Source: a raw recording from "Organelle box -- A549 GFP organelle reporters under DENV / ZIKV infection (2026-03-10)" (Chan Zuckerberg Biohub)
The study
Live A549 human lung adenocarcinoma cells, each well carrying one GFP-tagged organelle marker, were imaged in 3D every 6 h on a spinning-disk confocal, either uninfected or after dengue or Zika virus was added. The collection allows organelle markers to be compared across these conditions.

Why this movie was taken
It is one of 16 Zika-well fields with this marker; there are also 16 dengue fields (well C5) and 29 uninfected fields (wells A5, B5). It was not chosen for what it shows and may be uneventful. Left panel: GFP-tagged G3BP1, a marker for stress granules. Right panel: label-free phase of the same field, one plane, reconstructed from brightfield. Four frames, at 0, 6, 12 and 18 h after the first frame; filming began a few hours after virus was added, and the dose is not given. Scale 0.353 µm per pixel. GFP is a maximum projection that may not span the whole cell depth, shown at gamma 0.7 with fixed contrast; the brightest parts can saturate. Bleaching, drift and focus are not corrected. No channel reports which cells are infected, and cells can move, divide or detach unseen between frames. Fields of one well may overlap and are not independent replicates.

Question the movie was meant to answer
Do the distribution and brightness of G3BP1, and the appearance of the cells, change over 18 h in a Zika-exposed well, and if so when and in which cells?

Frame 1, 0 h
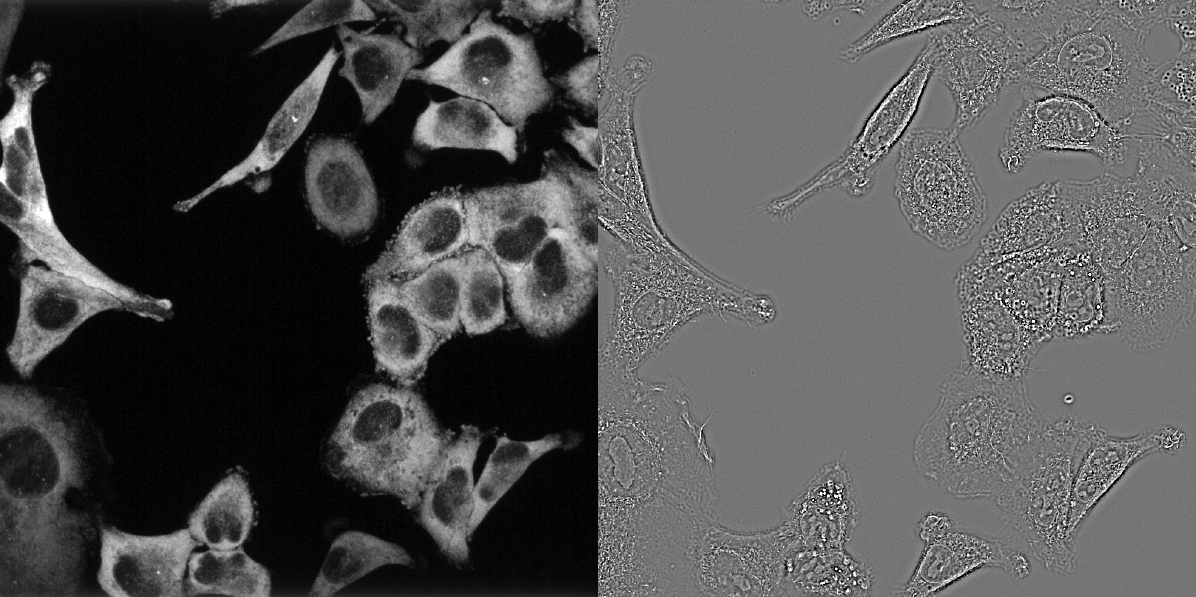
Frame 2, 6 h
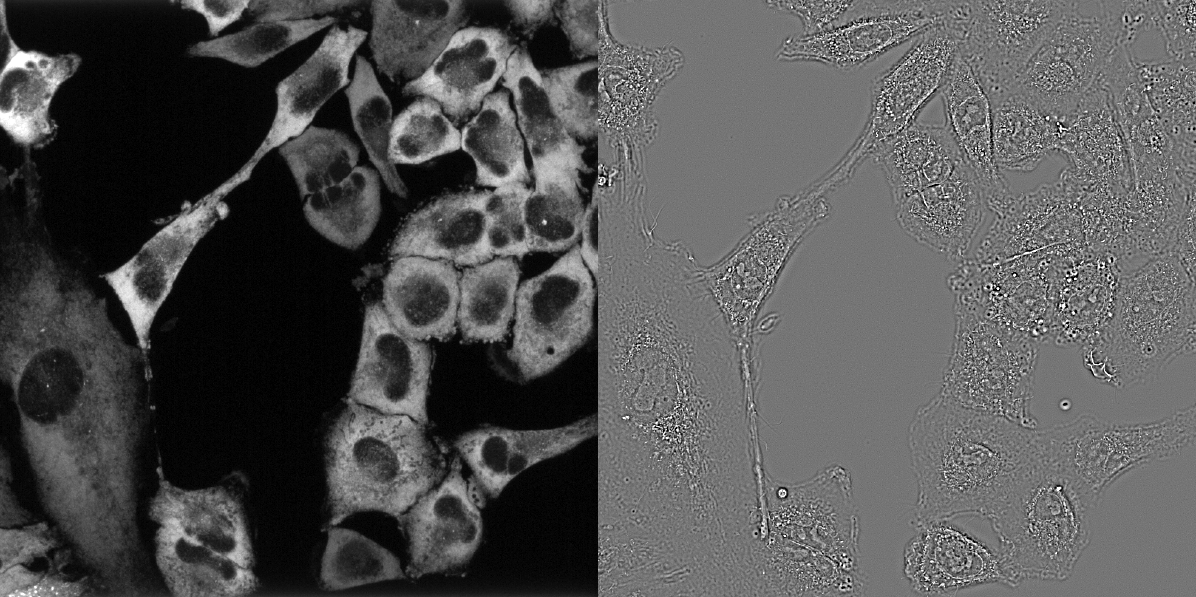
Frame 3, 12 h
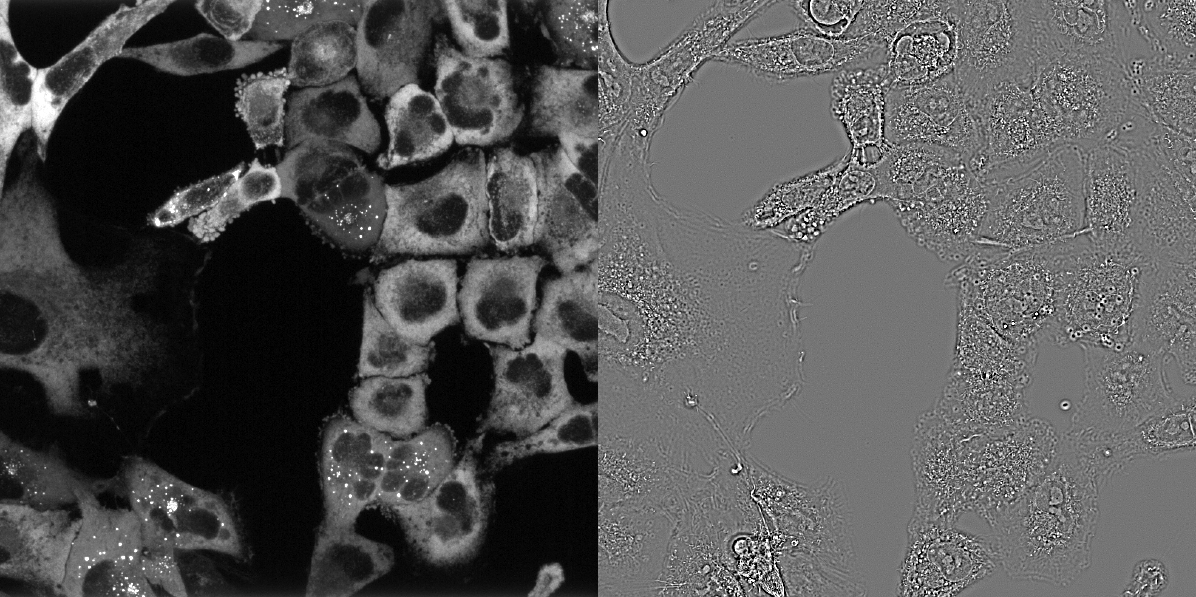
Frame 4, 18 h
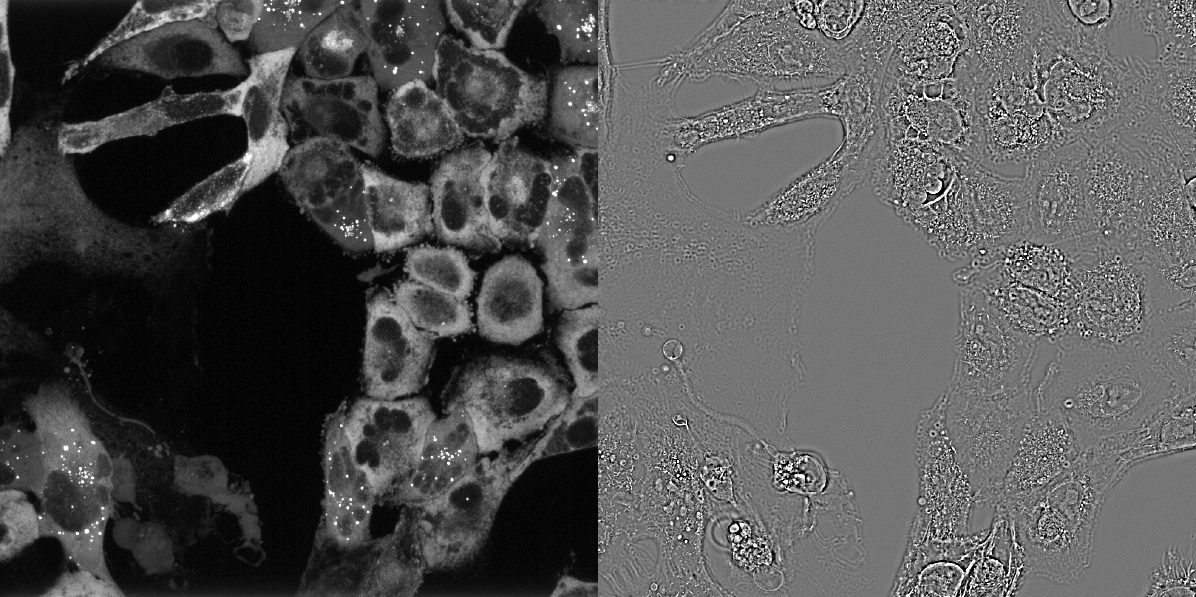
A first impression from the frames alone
Nuclear exclusion of G3BP1 weakens in cells that carry granules. In several granule-filled cells the nucleus is hard to distinguish from the cytoplasm, whereas dispersed neighbours have clearly dark nuclei. Condensation could deplete dissolved cytoplasmic G3BP1, or the protein could enter the nucleus. RNase L activation is known to send some cytoplasmic RNA-binding proteins into the nucleus as mRNA is degraded, so a true nuclear gain would favour that route over ordinary stress granules. Flatter nuclei with cytoplasm above and below would also reduce the contrast in projection.

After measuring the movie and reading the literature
Paler nuclei: dimmer cytoplasm shown, nuclear entry unproven
In all ten cells followed while bright G3BP1 granules appeared, the G3BP1 left in the cytoplasm became dimmer and smoother, but flattened images could not show whether any of the protein also entered the nucleus.

The decisive tests, single optical planes with a nuclear marker and RNase L or PKR knockouts, could not be run. Nuclear entry is therefore neither shown nor excluded, and no channel shows which cells are infected.

G3BP1 is normally cytoplasmic, so the nucleus looks dark. The first reader saw paler nuclei in granule-filled cells. In the main movie this is partly right: at 12 h the nucleus-to-cytoplasm ratio is 0.35 in granular against 0.18 in dispersed cells. But the granular group is six regions from four cells, dominated by two island cells with lobed nuclei. Other granular cells keep dark nuclei, and three of nine dispersed cells at 18 h are just as pale. The cytoplasm was equally bright in both groups at 12 h, so depletion does not explain this particular comparison; shape and overlap are more likely.

Following single cells through onset is the better test. In ten of ten cells, across four movies, dissolved cytoplasmic G3BP1 fell (x0.79, interval 0.72-0.85) and became more even. A second ring measure agreed: ten of ten, x0.85 against dispersed controls, which also dimmed but less. Applying the later granule mask to the earlier frame did not create the smoothing.

Over the nucleus the measures disagree. The median rose in five and fell in five (x0.93, 0.78-1.10). The darkest spot, least exposed to overlapping cytoplasm, rose in eight of ten, x1.18 against controls, with an interval of 0.98-1.40. The ratio rose in six of ten. Later, two of five followed granular cells brightened clearly over the nucleus and three did not. In the strongest case granules overlie the nucleus and the cell is changing shape. Projection can produce any of these nuclear changes.

Bright-spot density rose about 3.5- to 6-fold in three Zika fields and one dengue field, and fell in two uninfected fields. Each infected condition is a single well, so virus and well cannot be separated.

My reading, inferred at about 60%, is condensation plus projection: protein leaves the dissolved pool, the cytoplasm dims, and cell geometry sets the rest. Partial nuclear entry remains at about 30%. The nearest opened paper, PMC9651596, already reports RNase L-dependent movement of G3BP1 to the nucleus in A549 cells given poly(I:C), with PABPC1 measured in dengue infection. Small round RNase L-dependent bodies are also published; the spots here resemble them, but shape cannot decide.

The record reports no such result and no paper was found. What is left is live same-cell timing in Zika wells, worth z-planes but of low interest as it stands.

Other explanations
1. Some true nuclear entry, for example after RNase L mRNA decay (about 30%, as a partial contributor). For: published for G3BP1 in A549 with poly(I:C); darkest nuclear spot up in 8/10 at onset, x1.18 (0.98-1.40) against controls; later N rise in 2 of 5 cells. Against: median N up in only 5/10; 3 of 5 flat later; in the strongest case granules overlie the nucleus and the cell changes shape. A gain up to about 40% relative to controls is not excluded.
2. Cell height and nuclear shape alone, no role for granules. For: island cells have lobed nuclei; 3 of 9 dispersed cells at 18 h match them. Against as the sole cause: C fell and smoothed in 10/10. Likely dominant in the main-movie comparison; height was not measured.
3. Projection, bleaching, gamma, saturation or masking. Projection could produce the paleness and any apparent nuclear gain. The others do not readily explain the C fall: gamma inverted, dispersed steps fell less, mask control negative, few saturated pixels. Cell spreading could also lower C; ring mean with granules fell only log2 -0.08 (p=0.58 against controls), which fits redistribution but is not proof.
4. Mitotic or dying rounded cells with mixed compartments: seen by eye in infected and uninfected movies; not used.

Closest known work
Nearest, PMC9651596 (opened, passages): in A549 cells poly(I:C) sends G3BP1 and other RNA-binding proteins to the nucleus in an RNase L-dependent way, scored in granule-bearing cells; in dengue infection PABPC1 was measured. Same: cell line, protein, comparison of granule-bearing cells. Differs: fixed cells, poly(I:C) for G3BP1, no Zika passage returned. Left as new: only same-cell live timing in Zika wells, unresolved for the nucleus.
PMC7008361 (opened, passages): RNase L-dependent bodies are small, punctate and distinct from stress granules; live GFP-G3BP1 in U-2 OS.
PMC10830107 (opened, passages): A549 cells make only RNase L-dependent bodies in response to dsRNA; knockouts make stress granules; mentions stress granules assembled in Zika infection.
PMC8177694 (opened, passages): dengue-infected A549 cells often activate RNase L; cites Zika activating it.
PMC6613768 (opened, passages): Zika in Huh7 changes stress-granule protein distribution, modestly lowers G3BP1, about 10% of cells with foci.
PMC11998503 (search abstract only): pseudorabies IE180 takes G3BPs into the nucleus; different virus and mechanism.

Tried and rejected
- Point ROIs: some cytoplasm circles lay at cell edges or outside; ratios discarded.
- First automatic ring: missing values and a statistics crash; replaced by a check.
- A check masks were poor in a few cells; checked with mask-free measures and a strict 6-cell subset. The C fall held; N stayed unresolved.
- Mask artefact for cytoplasmic smoothing: tested, not the cause.
- My first version said N rose later in 2 of 4 cells; it is 2 of 5 counting main_LL. It also said dispersed cells did not dim; they did, but less. It omitted the darkest-spot rise.
- Frame-edge granular cells whose nucleus is out of view were left out; they can look nucleus-free because cropped.
- Cell height and single planes: not testable in this archive copy.

